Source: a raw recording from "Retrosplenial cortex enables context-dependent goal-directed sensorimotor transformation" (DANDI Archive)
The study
Thirsty head-fixed mice learn to lick for water within 1 s of a 3 ms deflection of one whisker, but only during one of two background noises, which alternate every 20 trials; licking after a 10 ms tone is always rewarded. The authors ask how context changes the flow of cortical activity from sensation to movement.

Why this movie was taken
It is one of many task recordings, not chosen for its content. It shows awake mouse RD054 (female, C57BL/6 listed), left dorsal cortex through the cleared skull, widefield. GCaMP6f in layer 2/3 excitatory neurons (line inferred, no usable genotype): brighter means more population calcium, but blood volume also alters brightness and is uncorrected. Single cells are not resolved. One dF/F panel, each pixel's 25th percentile subtracted, -3.5% (black) to +4.8% (white). Anterior right, lateral up, midline along the bottom; the top right corner is outside the brain and can flicker. 200 frames, 0.15 s apart (15 raw frames averaged), 0-29.85 s; pixels 27.8 µm. Brown noise (whisker rewarded): whisker deflection 2.9 s, first lick about 3.2 s, water; no-stimulus trials 18.8 and 27.6 s, no lick response. Other movements are not listed; motion and bleaching were not corrected.

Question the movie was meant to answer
Does cortical brightness change around the whisker, lick and no-stimulus events or at other times, and if so where and when?

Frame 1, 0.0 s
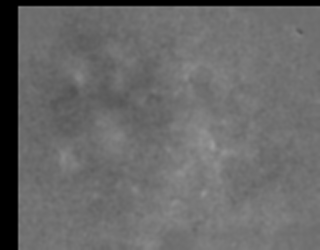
This is the left dorsal cortex of an awake, thirsty mouse: visual and retrosplenial areas lie posteriorly, whisker and other somatosensory areas laterally, and motor areas anteriorly. Layer 2/3 excitatory neurons carry GCaMP6f, so calcium entering during spiking raises fluorescence, and each pixel pools many cell bodies and their neuropil. From other work, a whisker deflection reaches contralateral barrel cortex through brainstem and thalamus within tens of milliseconds, then engages secondary somatosensory and whisker motor cortex. If the mouse licks, activity typically spreads through frontal and tongue-jaw motor areas and beyond. The experiment asks how context gates that route from sensation to licking; here brown noise means the whisker predicts water.

Nearly 3 s before the deflection, the cortex is in a quiet state: most of it sits close to its own low-activity baseline, with no area strongly active. The calm is not uniform. Posterolateral cortex is slightly dimmer, while small posterior patches and a diffuse central-to-medial zone, probably near the sensorimotor border, are slightly brighter, consistent with weak spontaneous activity. The small, sharp spots and curved edges may instead follow vessels, since blood volume is uncorrected. One frame cannot show whether the mouse is still or attentive.

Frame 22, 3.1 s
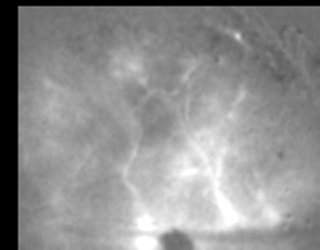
Sensory and motor cortex shift from weak, local fluctuations to a broad activation as the whisker is deflected and the mouse begins to lick. Until 2.1 s activity only drifts: posterolateral cortex dips near 0.6 s and recovers, and faint patches come and go centrally, as spontaneous or state-related activity would.

From about 2.3 s a posterolateral population and a fainter frontal one build together, standing out by 2.7 s, before the deflection. The posterior focus lies about 1.5 mm behind barrel cortex, probably in visual cortex, and the frontal one between anterolateral and whisker motor cortex, so the pair is spontaneous or movement-related rather than a whisker response. In the frame that contains the deflection barrel cortex rises by about 1%, followed by secondary somatosensory cortex at 3.0-3.1 s. That order fits the known whisker route (PMC8285666), but barrel cortex forms no separate focus against the activity already there.

By 3.1 s brightening is widespread and strongest medially, while a patch between barrel and tongue-jaw cortex stays dim. Lick preparation and movement probably recruit these circuits, yet the sharpest signal follows veins converging on the midline. Such veins also brighten around licking in a GFP mouse, whose fluorescence ignores calcium, so venous blood or brain motion probably adds to the medial rise.

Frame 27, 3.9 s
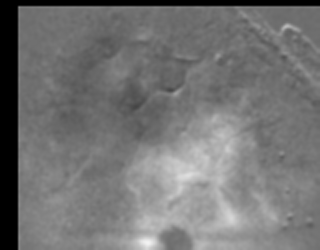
Medial sensorimotor cortex and its veins peak just after the first lick, then subside while the rest of the dorsal cortex returns toward baseline. The signal builds there through 3.3 and 3.5 s, clipping the display near the midline, whereas the lateral somatosensory focus fades and posterior cortex dims. Lick- and posture-related motor circuits, with sensory feedback from the movement, probably outlast the initial broad recruitment.

Calcium is only part of this medial peak. It is brightest along veins draining to the midline sinus, and in a GFP mouse licking in the same task a similar vein tree and the midline brighten by about 1-2%. Such veins lose blood early at locomotion onset (PMC11931294), and calcium-independent midline and frontal rises are known in a whisker-lick task (PMC8285666). Tongue-jaw motor cortex gains about 2% by 3.3 s, with no comparable early rise in the GFP mouse, so firing there is better supported.

From 3.6 s the medial signal falls quickly, leaving a moderate central patch at 3.9 s. Spiking probably dropped around 3.5 s, but refilling veins would look similar; this does not show that licking stopped. The central-lateral dim zone persists, through reduced firing or more blood. At 3.8 s relief-like edges appear along vessels and the brain border, so a shift of the brain contributes to the drop.

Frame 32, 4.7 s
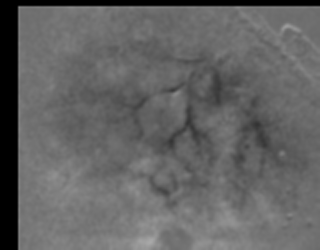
Blood now probably shapes this signal as much as calcium does. Medial sensorimotor cortex keeps its moderate activity until about 4.2 s, then fades close to baseline by 4.7 s, as expected if the lick-related population stops firing strongly and GCaMP6f decays.

Meanwhile surface vessels darken in sequence: a short anterolateral segment from 4.1-4.2 s, a branching central tree and an anterior segment by 4.3-4.5 s, then a medial loop by 4.7 s. Their branches are mostly dark throughout, without the paired bright-dark edges of motion, and edges at the brain border weaken. This fits functional hyperaemia: in other work, active neurons and their neighbours trigger arteriole dilation within about a second, and the added haemoglobin absorbs light. The delay of 1-1.5 s after the deflection and first lick matches.

The dim tissue around these vessels therefore cannot be read as inhibition, and some of the medial fall may be absorption.

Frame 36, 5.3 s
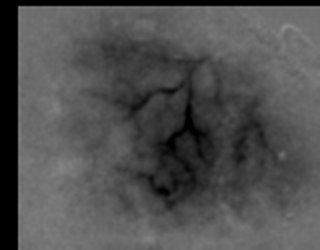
Blood volume now dominates the signal: the vascular response begun before 4.7 s deepens and spreads into tissue. The central arterial-looking tree and medial loop darken fastest between 4.8 and 5.1 s, then more slowly, parts of them clipping to black, and surrounding sensorimotor and lateral cortex dims diffusely while posterior and far-lateral cortex changes little. This fits dilation passing from surface vessels into the capillary bed of the recently active territory, about 2 s after the first lick. The vessels look wider, but stronger absorption alone could do that. The short anterolateral segment, among the first to darken, is already fading, so the timing differs between vessels.

Neurons still fire beneath this: a compact lateral focus at secondary somatosensory cortex and a medial central one, well behind whisker motor cortex, brighten at 4.8 s, persist at 5.0 s and are gone by 5.1 s. Their brevity and co-timing suggest calcium in linked populations, perhaps whisker somatosensory and limb or parietal areas during a small movement, although no event is listed.

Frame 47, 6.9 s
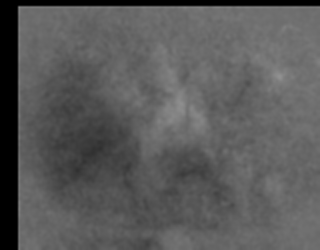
The vascular response peaks and then drains away, while renewed neural activity appears in somatosensory cortex. Blood absorption deepens until about 5.6 s, when the central tree and nearby tissue clip to black; the vessels then fade and are almost invisible by 6.6-6.9 s, about 3.5 s after the first lick, as expected when dilated arterioles regain tone. Only a diffuse medial patch remains dim, perhaps blood leaving tissue more slowly.

Between 5.6 and 5.8 s, posterolateral cortex, probably including barrel cortex, brightens abruptly while a dark arterial branch still crosses it. That speed and the persisting vessel favour calcium over blood clearance alone. The activity contracts toward central sensorimotor cortex by 6.3-6.6 s and lies farther anterior by 6.9 s, resembling a travelling wave or successive recruitment, although clearing blood could unmask the last part. No event is listed; whisking or licking is possible.

Posterior cortex dims broadly, mostly after 6.6 s, without a vessel pattern; reduced firing or tissue blood volume could explain this.

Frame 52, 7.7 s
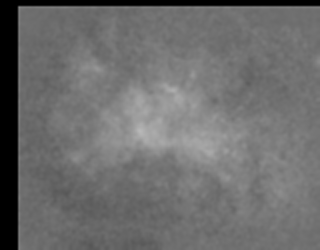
Somatosensory cortex becomes active again, and the activity widens into neighbouring areas with no listed event. The central patch expands laterally and anteriorly by 7.0-7.2 s, then posteriorly by 7.4 s. By 7.7 s its lateral-anterior part has weakened, while its medial edge is strongest and an arm reaches anteromedially toward motor cortex. Such shifting recruitment suggests spontaneous or movement-related activity passing through connected sensorimotor areas; whisking, grooming-like movements or licking could drive it, but behaviour is not visible.

Posterior cortex recovers from lateral to medial, losing most of its dimness by about 7.5 s, and a small lateral focus between auditory and secondary somatosensory cortex appears at 7.5 s. The dimness could be a brief drop in firing or blood in the tissue: in a GFP mouse diffuse dark areas without a vessel pattern form and clear at similar rates, so neither speed nor the missing vessels decides it. The medial patch also clears, consistent with blood leaving. Thin bright streaks probably mark vessels holding less blood or moving slightly.

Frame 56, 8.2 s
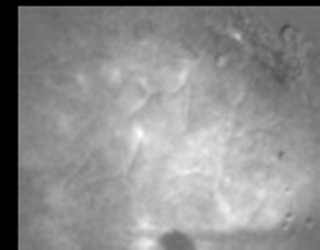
Sensorimotor cortex passes from focal activity to abrupt, near-global recruitment, probably because the mouse starts a movement. First, the activity seen at 7.7 s sharpens into two foci by 7.8 s, one central and one anteromedial, resembling connected somatosensory and motor populations. At 8.0 s it widens laterally and medially; by 8.1 s the central focus is strongest while the anteromedial one has softened, so activity is still shifting between areas.

Within one frame, by 8.2 s, most of the cortex brightens, especially medial and frontal motor areas, while far posterior cortex changes less. This medial-frontal emphasis recalls the lick at 3.1-3.5 s, so licking or a body movement is plausible, though no event is listed.

Calcium probably contributes to the diffuse rise. However, part of the medial gain again follows veins near the midline, which brighten during licking even in a GFP mouse, and sharp vessel edges with disturbance at the anterolateral brain border show brain motion, so its size is uncertain.

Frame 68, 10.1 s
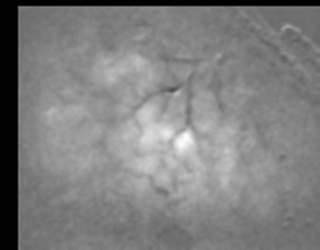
Limb and trunk sensorimotor cortex probably drives or receives feedback from a second phase of the movement begun at 8.2 s. The broad frontal-medial recruitment subsides by 8.6 s to a central band. By 8.9 s a ring of activity surrounds a dimmer medial core, while a lateral focus at secondary somatosensory cortex stays active and strengthens to about 3% by 9.8 s. Between 9.2 and 9.4 s the central-medial population brightens abruptly and clips the display; by 9.8 s it has filled the core, and a separate strip anterior to it has joined. Such compact, sharply bounded activity fits limb or posture circuits better than licking alone, though behaviour is unseen.

Relief-like edges from 8.9 to 9.8 s suggest sustained brain displacement, but cannot explain the filled patch.

By 10.1 s the central-medial signal has lost a third to a half of its strength, leaving one focus standing out in the fork of the central vessel tree. Firing probably fell, helped by absorption: the tree, already somewhat darker by about 9.6 s, and the medial loop now stand out, 1-2 s after the 8.2 s burst, suggesting another hyperaemic response.

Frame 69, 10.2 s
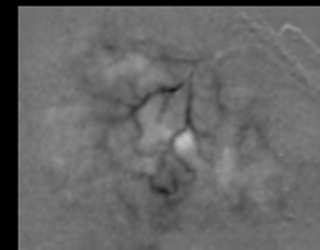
Sensorimotor cortex is losing its movement-related activity while the blood response to it becomes visible. The drop is broad: within one frame most of the central-medial signal fades, leaving weak lateral and anterior patches. The small focus in the fork of the central vessel tree also dims but still stands out, so a local, probably limb or trunk, population may still be active or decaying more slowly.

The central tree, its posterior branches and the medial loop darken sharply, following much the same vessels as after the first lick and supporting a second hyperaemic response. Dilation alone is probably too slow for so large a 0.15 s step. Fading calcium glow probably unmasks vessels already filling, and the loss of a bright-dark edge on the lateral branch suggests that the brain is also settling back.

The focus is outlined by vessels, so its sharp boundary is weaker evidence for a discrete limb area than the last note implied.

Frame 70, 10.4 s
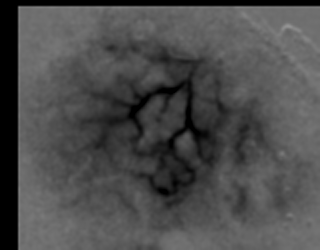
Blood now takes over the signal as the movement-related activity drains away. The central vessel tree, its posterior branches and the medial loop deepen together and partly clip to black, while the surrounding sensorimotor tissue, and cortex posterior and lateral to it, dims diffusely. Far-posterior cortex changes less. Darkening along whole vessel branches without bright-dark pairs, while the vessels and anterolateral brain border hold their positions, fits arterial dilation with blood filling the local capillary bed. It comes about 2 s after the 8.2 s burst but only about 1 s after the 9.2-9.4 s surge, so both probably contribute.

The small focus in the fork of the tree loses most of its brightness and now barely exceeds its surroundings. That favours decaying calcium, with added absorption, over the continued local firing considered at 10.2 s. The weak lateral and anterior patches fade too, but absorption hides how far firing has fallen, so this dimness is not evidence of inhibition.

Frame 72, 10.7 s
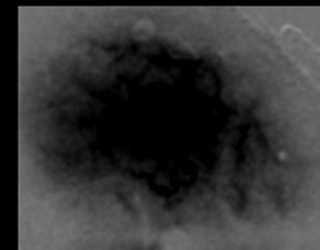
The hyperaemic response probably spreads from surface arteries into the tissue they supply, as the last movement-related calcium signal fades. At 10.5 s the central tree merges with the tissue around it, most completely near its anterior fork, while islands between its branches stay faintly visible. By 10.7 s nearly all of central sensorimotor cortex clips to black and a dim halo extends laterally and posteriorly. Far-posterior cortex and the medial and anterolateral rims change much less, so the effect is regional. The border and smaller vessels hold their positions, arguing against a sideways shift.

This is wider and faster than the response near 5 s, perhaps because the preceding activity was stronger and longer. So large a fall in 0.3 s is quick for dilation alone, so lower firing probably adds to it. Clipping hides the depth and any remaining activity. The former fork focus shrinks to a sliver and almost vanishes, again fitting decay plus absorption.

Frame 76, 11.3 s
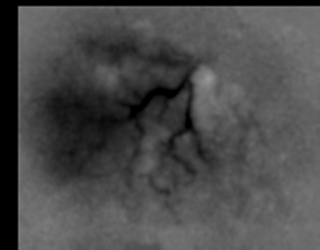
Tissue across sensorimotor cortex recovers while its surface arteries are still full of blood, probably because capillary blood drains and neurons also resume firing. Recovery starts just anterior to the central vessel tree at 10.8-10.9 s. By 11.1 s the tissue between the branches has also begun to re-emerge, and by 11.3 s the anterior strip is brightest, with a focus at its lateral end, in or near orofacial somatosensory cortex. The trunk stays nearly black, although finer branches fade.

This pattern alone does not reveal a firing lull. In a GFP mouse doing the same task, tissue also re-emerges between dark vessels within a few tenths of a second. Recovery here is somewhat steeper, up to about 2.4% in 0.3 s against 1.4%, so resumed firing may help, most plausibly in the lateral focus, which rises above baseline.

The recovery is patchy: a compact medial area in the fork dims again at 10.9 s before recovering, and posterior cortex darkens further until 11.0 s, without a vessel pattern, as anterior cortex recovers. A small patch near secondary somatosensory cortex brightens by 11.3 s. The low signal thus shifts backward, through reduced firing, tissue blood or both.

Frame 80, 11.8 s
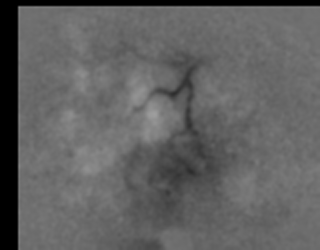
Posterior cortex loses its dimness within about half a second, while activity in sensorimotor cortex shifts posteriorly. The posterior dimness lifts steeply by 11.4-11.6 s and has gone by 11.7 s; by 11.8 s small patches there exceed their surroundings. Resumed firing, perhaps in a spontaneous or arousal-related wave, is likely for the patches, but the lifting itself is no faster than blood clearing from tissue in a GFP mouse, where diffuse dark areas can also lack a vessel pattern.

The population anterior to the vessel tree fades between 11.6 and 11.7 s, just as one behind the fork, close to barrel cortex, brightens, joined across the artery by a lateral neighbour at 11.8 s. A faint anteromedial patch appears with them, recalling the linked sensory and motor foci at 7.8 s. No event is listed.

The arterial tree thins and its posterior branches vanish, suggesting returning tone, although brighter tissue also hides them. Medial sensorimotor cortex dims briefly until about 11.6 s and then starts to recover, but more slowly than its neighbours, so it is the darkest area left at 11.8 s, through reduced firing or lingering tissue blood.

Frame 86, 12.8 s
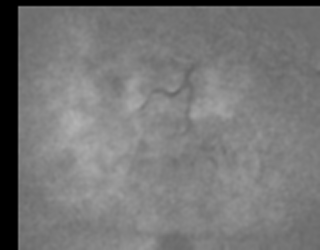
Activity passes backward from somatosensory cortex into posterior, probably visual and neighbouring association, areas, then reappears farther forward. The population behind the fork broadens at 12.0 s and fades by 12.4 s. A small lateral neighbour at the tip of the posterior arterial branch, in or near barrel cortex, peaks at 12.3-12.4 s, as posterior cortex brightens into a band reaching medially by 12.6 s. At 12.8 s a patch anterior to the artery, near orofacial somatosensory cortex, strengthens within one frame. This resembles successive recruitment of connected areas; arousal or movement could drive it, but no event is listed.

Medial cortex loses most of its dimness by 12.2-12.3 s, then the remainder more slowly. Resumed firing may help the fast phase, while blood draining probably sets the slow one, since the arterial tree fades steadily throughout. It is nearly gone about 3.5 s after the 9.2-9.4 s surge, matching the first response's recovery after the lick.

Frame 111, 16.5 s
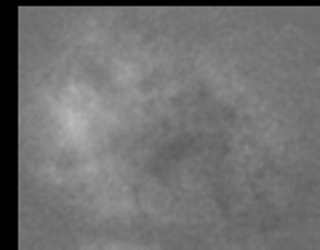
Sensorimotor cortex passes through a wave that becomes nearly global, draws a weak blood response, and gives way to a low-activity state. By 13.3 s a broad medial sensorimotor population is active, including an oblique strip medial to the artery. At 13.7-13.8 s most of the cortex is engaged, the largest recruitment since 10 s, with a compact central-medial population strongest (about 3%) and frontal cortex joining. A brief disturbance at the brain border at 13.7 s suggests that a movement accompanied it, though no event is listed. By 14.0 s the strongest activity lies in two posterolateral foci, one beside barrel cortex and one probably visual, with a band still reaching medially.

The arterial trunk redarkens at 14.1-14.6 s, with the orofacial tissue just anterior to it, and clears by 15.0 s. This is about a quarter to a third as strong as the earlier responses, so dilation probably scales with the activity before it.

At 15.3 s central cortex is diffusely dim, except for a compact focus just medial to the artery that fades by 15.5 s, when a secondary somatosensory focus peaks. The dimness then shifts, lying medially at 16.5 s while posterior, probably visual, cortex brightens; the artery is now invisible, so reduced firing probably explains much of it, though tissue blood could contribute.

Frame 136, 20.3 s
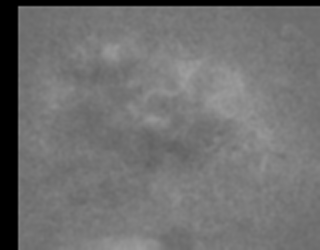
Spontaneous activity keeps moving between posterior, somatosensory and motor cortex, and the no-stimulus trial at 18.8 s does not visibly interrupt it. The posterior, probably visual, population strengthens and widens by 17.1 s, alongside a compact central focus, then weakens by 17.7 s. By 18.3 s, before the trial, a sharply bounded population at the medial side of barrel cortex is active together with a broad frontal band, another example of paired sensory and motor recruitment.

At 19.1 s activity lies in separate auditory-secondary somatosensory, central-lateral and frontal patches while posteromedial cortex dims. It fades by 19.5 s, but at 19.8-20.0 s, about 1.1 s after the trial, posterior visual and association cortex bursts again to about 2.5%, before fading to a weaker anterior-lateral patch and small foci at 20.3 s. Such bursts also come without trials, so no link is shown. With no cue and no lick response, the medial-frontal surge seen around the lick is absent, supporting its link to the whisker-lick sequence or its movement.

The arterial tree does not clearly redarken, so these modest waves probably evoke little visible hyperaemia.

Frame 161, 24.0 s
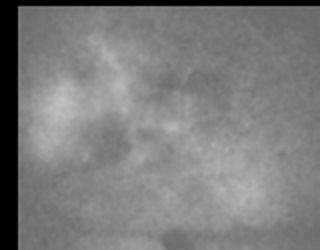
Spontaneous activity switches between a posterior network and a medial one, ends in a strong lateral somatosensory burst, then engages several areas, with no listed event. Posterior cortex is dim at 20.4 s, then bursts to nearly 3% at 20.6-20.7 s in a crescent through visual and association areas. By 21.0-21.2 s activity has moved into a band along the midline, probably spanning medial motor to retrosplenial cortex, with a posterior, probably visual, focus still active. Central-lateral cortex dims by 21.5 s, and dimness spreads to auditory and secondary somatosensory cortex by 21.8-22.2 s, when the band has faded and posterior cortex takes over again, widening until 23.4 s.

At 23.6-23.8 s the strongest activity lies between barrel and secondary somatosensory cortex, reaching about 3%. By 24.0 s the anteromedial part of the posterior population has gone dim, leaving a far-posterior patch and an oblique lateral strip, while anteromedial, probably motor, cortex brightens again. Such a local fall, without a vessel pattern and beside rising neighbours, favours reduced firing; the main artery stays unobtrusive.

The brain border shows no shift during the medial activity, so a large brain movement is unlikely to explain it, although small movements of the mouse could still drive the network.

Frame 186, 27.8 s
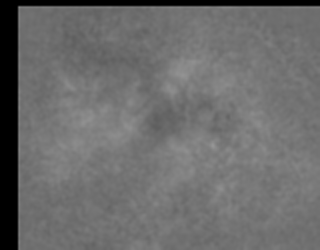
Spontaneous activity becomes broad, breaks into local bursts, subsides, then recruits medial and finally posterior cortex. By 24.2 s the posterior population has filled its dim gap while frontal motor cortex peaks; by 24.6 s central-lateral somatosensory cortex joins as the frontal signal weakens. By 25.2 s only compact foci stand out, the strongest posterior to the central vessel tree, close to barrel cortex, and these fade into a low-activity state by 25.8 s.

At 26.0-26.3 s a compact central-medial sensorimotor population bursts to about 2% while posterior, probably visual, cortex goes dim, and at 26.4 s the dimness lies farther back. Posterior visual and association cortex then brightens broadly by 27.2 s with weaker lateral and anterior activity. The two territories again take opposite states, without visible displacement of the brain border.

The central artery looks bright at 25.8-26.6 s, probably because it holds less blood than during its earlier dilations, which may have lowered its baseline.

At 27.8 s, about 0.2 s after the no-stimulus trial, activity is fading without a medial-frontal surge, consistent with no lick.

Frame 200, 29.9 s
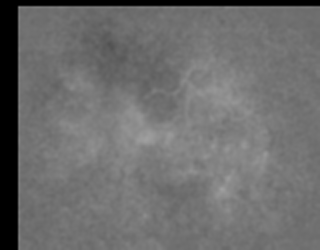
A brief burst in posterior cortex gives way to medial sensorimotor activity, then to weaker scattered activity, continuing the spontaneous exchange between networks. By 28.1 s only tissue around the central artery is mildly active while posteromedial cortex dims, and by 28.4 s dimness covers most of posterior cortex. Within one frame, at 28.5 s, a posterior, probably visual, population becomes strongly active with smaller lateral, perhaps barrel, foci, but it is gone by 28.8 s, a speed that favours calcium over blood. The abrupt switch resembles a low-activity state ending together across the area. A medial band then replaces it, concentrating into sensorimotor cortex by 29.1 s, as lateral and posterior cortex dims again. By 29.6 s activity lies behind and medial to the artery, and by 29.9 s it is weak and patchy while posterolateral cortex dims.

The posterior burst comes about 0.9 s and the medial rise more than 1 s after the no-stimulus trial, and the medial rise is weaker than around the lick, so neither is probably a response to the trial. The brain border does not shift, so motion is an unlikely source, though a small movement could drive either network.

The bright artery, fading by 29.6 s, probably holds little blood and then slightly more.

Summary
In layer 2/3 of mouse dorsal cortex, connected sensory and motor populations exchange activity, and surface arteries deliver blood to active tissue a second or more later. The quiet cortex (0.0 s) showed paired posterior, probably visual, and frontal foci by 2.7 s. Barrel and then secondary somatosensory cortex rose with the deflection, followed by broad recruitment by 3.1 s. Medial sensorimotor cortex and its veins peaked near 3.5 s, just after the first lick, and faded by 4.7 s. Arteries darkened from about 4.1 s, tissue was darkest near 5.6 s, and vessels recovered by 6.9 s. An unlisted, probably movement-related burst at 8.2 s and a medial surge at 9.2-9.4 s preceded stronger arterial darkening (10.4 s). Tissue between the branches nearly vanished at 10.7 s and was re-emerging by 11.1-11.3 s. A third, smaller near-global wave (13.7-13.8 s) was followed by weak arterial darkening (14.1-14.6 s). Activity then moved among posterior, somatosensory and medial networks until 29.9 s, without clear vascular darkening.

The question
Partly. Brightness rose broadly around the whisker-lick sequence (3.1-3.5 s), most in medial sensorimotor cortex. Barrel cortex gained about 1% in the frame of the deflection, but over ongoing activity; the 2.7 s foci lay outside it and came before the deflection. Sensation, licking and reward cannot be separated: deflection and lick are only 0.3 s apart and frames average 0.15 s. A GFP mouse in the same task shows similar bright midline veins around licking, so part of the medial peak is not calcium; the tongue-jaw motor rise is better evidence. Around the no-stimulus trials (19.1 and 27.8 s) there was no medial-frontal surge; later posterior bursts (20.0, 28.5 s) and a weak medial rise (28.8-29.1 s) were probably unrelated. Large changes also occurred without listed events, especially at 8.2-9.4 and 13.7-13.8 s. Darkening at 4.1-5.6 and 10.1-10.7 s is partly vascular, and brain motion contaminates the peaks at 3-4.5 and 8.2-10 s. One rewarded trial and one context cannot show context dependence.

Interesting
1. The vascular response seems graded. Arteries darkened strongly after the lick and the 8-9 s surge, about a quarter to a third as much after the 13.8 s wave, and not clearly after later waves. Dilation may depend on activity strength, duration or arousal. I am fairly confident of hyperaemia, which also appears in the GFP mouse, but unsure of the rule. Reflectance or calcium-independent imaging, with pupil recording, would test it.

2. Central sensorimotor signal collapsed from 10.1 to 10.5 s, by up to about 3% in one frame, roughly twice the fastest blood-related fall in the GFP mouse, so firing probably stopped abruptly as blood arrived. Whether a firing lull then ended at 10.8-11.3 s is open, because tissue also re-emerges between dark vessels in the GFP mouse. Confidence is moderate for the fall and low for the lull; clipping hides the depth. Haemodynamic correction and simultaneous electrophysiology would test it.

3. Posterior cortex can switch from diffusely dim to strongly active within one frame (20.4-20.6, 28.4-28.5 s), and often alternates with medial cortex (21.2, 26.1, 29.0 s). A shared low-activity state ending abruptly, or a change in arousal, could explain it. Calcium is likely, because the rise is fast and the brain border does not move; the cause is a guess. Face and body video with electrophysiology would test it.

